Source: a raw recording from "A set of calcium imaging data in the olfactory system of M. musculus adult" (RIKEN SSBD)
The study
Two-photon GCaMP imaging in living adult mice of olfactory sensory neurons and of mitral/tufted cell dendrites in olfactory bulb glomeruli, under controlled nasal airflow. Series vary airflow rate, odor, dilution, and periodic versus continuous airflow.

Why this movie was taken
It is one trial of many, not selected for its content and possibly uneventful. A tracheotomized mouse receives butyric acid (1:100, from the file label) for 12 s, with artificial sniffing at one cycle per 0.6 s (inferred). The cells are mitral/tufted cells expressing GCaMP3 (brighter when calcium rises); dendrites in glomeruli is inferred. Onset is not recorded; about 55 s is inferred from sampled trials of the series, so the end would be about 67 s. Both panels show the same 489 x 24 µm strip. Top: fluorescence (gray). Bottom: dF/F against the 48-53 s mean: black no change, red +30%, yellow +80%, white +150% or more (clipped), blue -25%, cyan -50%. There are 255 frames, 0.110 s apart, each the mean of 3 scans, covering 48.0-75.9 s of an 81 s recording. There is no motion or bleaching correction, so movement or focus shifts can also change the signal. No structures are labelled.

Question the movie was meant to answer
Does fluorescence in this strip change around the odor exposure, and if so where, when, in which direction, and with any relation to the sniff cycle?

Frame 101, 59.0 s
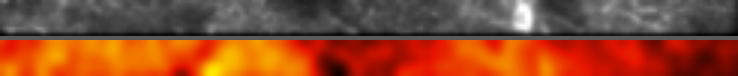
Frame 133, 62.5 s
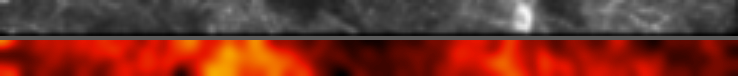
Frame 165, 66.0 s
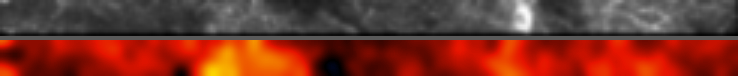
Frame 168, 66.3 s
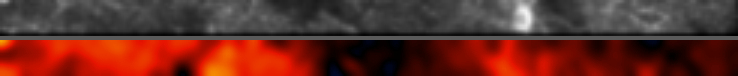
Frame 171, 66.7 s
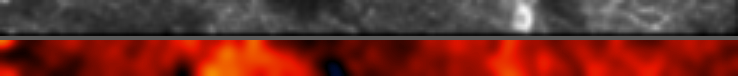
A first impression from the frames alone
Odor splits a previously synchronous sniff ripple into two phases about 0.2 s apart. Seen: before odor the stretches crest together every 0.6 s. During odor the far end crests about 0.2 s (a third of a cycle) before the others on each cycle examined, so that near 66.3 and 66.9 s it rises while the others fall. Established: mitral and tufted cells can prefer different sniff phases. Inference: the odor itself may re-phase airflow-driven activity differently per glomerulus, through receptor kinetics or affinity or through local inhibition, so phase shift relative to the clean-air phase could carry odor information. A constant third-cycle offset is hard to get from one rigid rocking movement.

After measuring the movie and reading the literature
Butyric acid splits the sniff rhythm between glomeruli
In clean air all parts of this strip of mouse olfactory bulb brighten nearly together with each artificial sniff, but in this one trial of butyric acid one patch brightens about 0.2 s before the rest on 18 of 18 cycles, which fits the known idea that each glomerulus answers an odor at its own time in the sniff.

No pump record, second trial, other odor or dilution, reference channel or axial-motion measure was available. What follows is therefore a well-measured pattern in one trial with an untested cause.

Each artificial sniff makes this strip of mitral/tufted dendrites brighten and dim at 1.66 Hz. In clean air the left patch, farthest from the bright cell, crests 32 ms after the right side (positive in 10 of 11 cycles). During butyric acid it crests 215 ms before it in 18 of 18 cycles, after two transition cycles at -55 and -82 ms. All 164 left pixel columns lead by 173-216 ms, while all 530 columns from x=200 to 730 stay within 75 ms of the right side. The border is sharp, about 120 µm from the left edge. The first reader's observation is confirmed, with the corrections that clean-air synchrony was not exact and that the neighbouring patch had little clean-air ripple to shift.

Processing did not make it. Undoing or keeping the display gamma, skipping baseline division, using alternate frames, or removing in-plane motion terms gives -199 to -204 ms, and a simulated 0.3 px shift changes brightness by at most 0.23%. Three-scan averaging and fixed scan order cannot change lag with odor. Fitted vertical shifts oscillate and do not all crest together, so focus movement mixed with calcium remains possible.

The best explanation is glomerulus-specific timing of odor drive within the sniff. The left patch also decays sooner at odor end. Against a simple latency account, its first odor onset leads the right side by less than about 80 ms, and the two overlap at 25% of peak. Rise, decay, adaptation or inhibition must add to the lag, and kinetic differences alone are not ruled out. The first reader's stronger claim, that odor re-phases an airflow rhythm, is not established: an odor ripple added to an unchanged airflow ripple fits as well. Which group moved depends on assumed pump constancy.

The idea is ordinary for the field. The nearest paper opened, PMC8059884, shows glomerulus- and odor-specific inhalation timing on mitral/tufted dendrites; PMC6397951 and PMC7378796 report related latencies and odor-evoked phase advance. The probable source, Iwata, Kiyonari and Imai 2017, names phase coding of odor identity in its title but could not be opened; a later paper cites it for this (PMC12506969). What might be left is the size of this one relative shift, which that paper may already plot.

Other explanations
1. In-plane movement: excluded as the source. Shifting the mean image by 0.3 px changes regional brightness by at most 0.23%, against a ripple of 7-15%; regressing out image gradients leaves -203 ms. Measurement against me: fitted vertical shifts do oscillate at sniff frequency (0.16-0.31 px) and do not all crest together (left 143, right 104, triangle 232 ms), so the tissue may not move as one rigid piece, or brightness change contaminates the fit.
2. Axial (focus) movement: about 5% for the split, not testable here. Pure rocking gives 0 or about 300 ms rather than 200 ms, and the ripple persists uniformly in bright and dark pixels; a mix of focus and calcium is not excluded.
3. Scan timing or three-scan averaging: excluded. A scan lasts about 0.037 s, order is fixed, and lag changes from +32 to -215 ms; odd and even frames agree.
4. Different response or indicator kinetics with identical input timing: about 15% as sole cause, and probably a contributor. For: left decays sooner; onset difference is small. A single first-order stage can delay by at most 151 ms, but two stages could reach 302 ms, so kinetics cannot be ruled out.
5. True re-phasing of the airflow ripple versus adding an odor ripple to it: cannot tell. An added component (left 0.156 cresting at 261 ms, right 0.111 at 575 ms) reproduces the data.
6. Local inhibition delaying the late group: untested.

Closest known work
Nearest opened: PMC8059884 (passages): glomeruli activated by one odor differ in inhalation-linked onset and duration, and one glomerulus shows different dynamics for different odors. Same: glomerulus- and odor-specific timing on mitral/tufted dendrites. Differs: glutamate sensor, slow artificial inhalation, no clean-air phase as reference in the passages read.
PMC6397951 (passages opened): glomerulus-specific onset latencies over about 150 ms in juxtaglomerular cells; notes that odors shift these cells' respiration phase. Differs: interneurons, onset only.
PMC7378796 (passages opened): odor-evoked phase advance in putative mitral cells (206.7 versus 268.6 ms). Differs: single cells, smaller shift, no glomerular map.
PMC12506969 (passages opened): used only for how it cites Iwata.
PMC6597857 and PMC3610170 (passages opened): less close.
Iwata et al. 2017: not opened; closest by title.
Left as new after these: only the particular within-strip case, a 0.24 s relative shift between neighbouring patches that were nearly in phase in clean air; this may well be in Iwata et al.

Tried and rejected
Phase correlation for motion failed on a library option and was replaced by gradient regression and a simulated shift. Fixing sniff frequency at 1/0.6 Hz for absolute phase was rejected: for three of the four regions it lies outside the fitted interval during odor, and outside for all in-odor fits it changes apparent shifts by about 50 ms. Phases after 69 s were not interpreted (SEM up to 72 ms). An earlier-onset account of the whole lag was withdrawn, because onset differs from the right side by less than about 80 ms. The claim that response kinetics cannot produce 200 ms was also withdrawn, since it holds for only one filter stage.

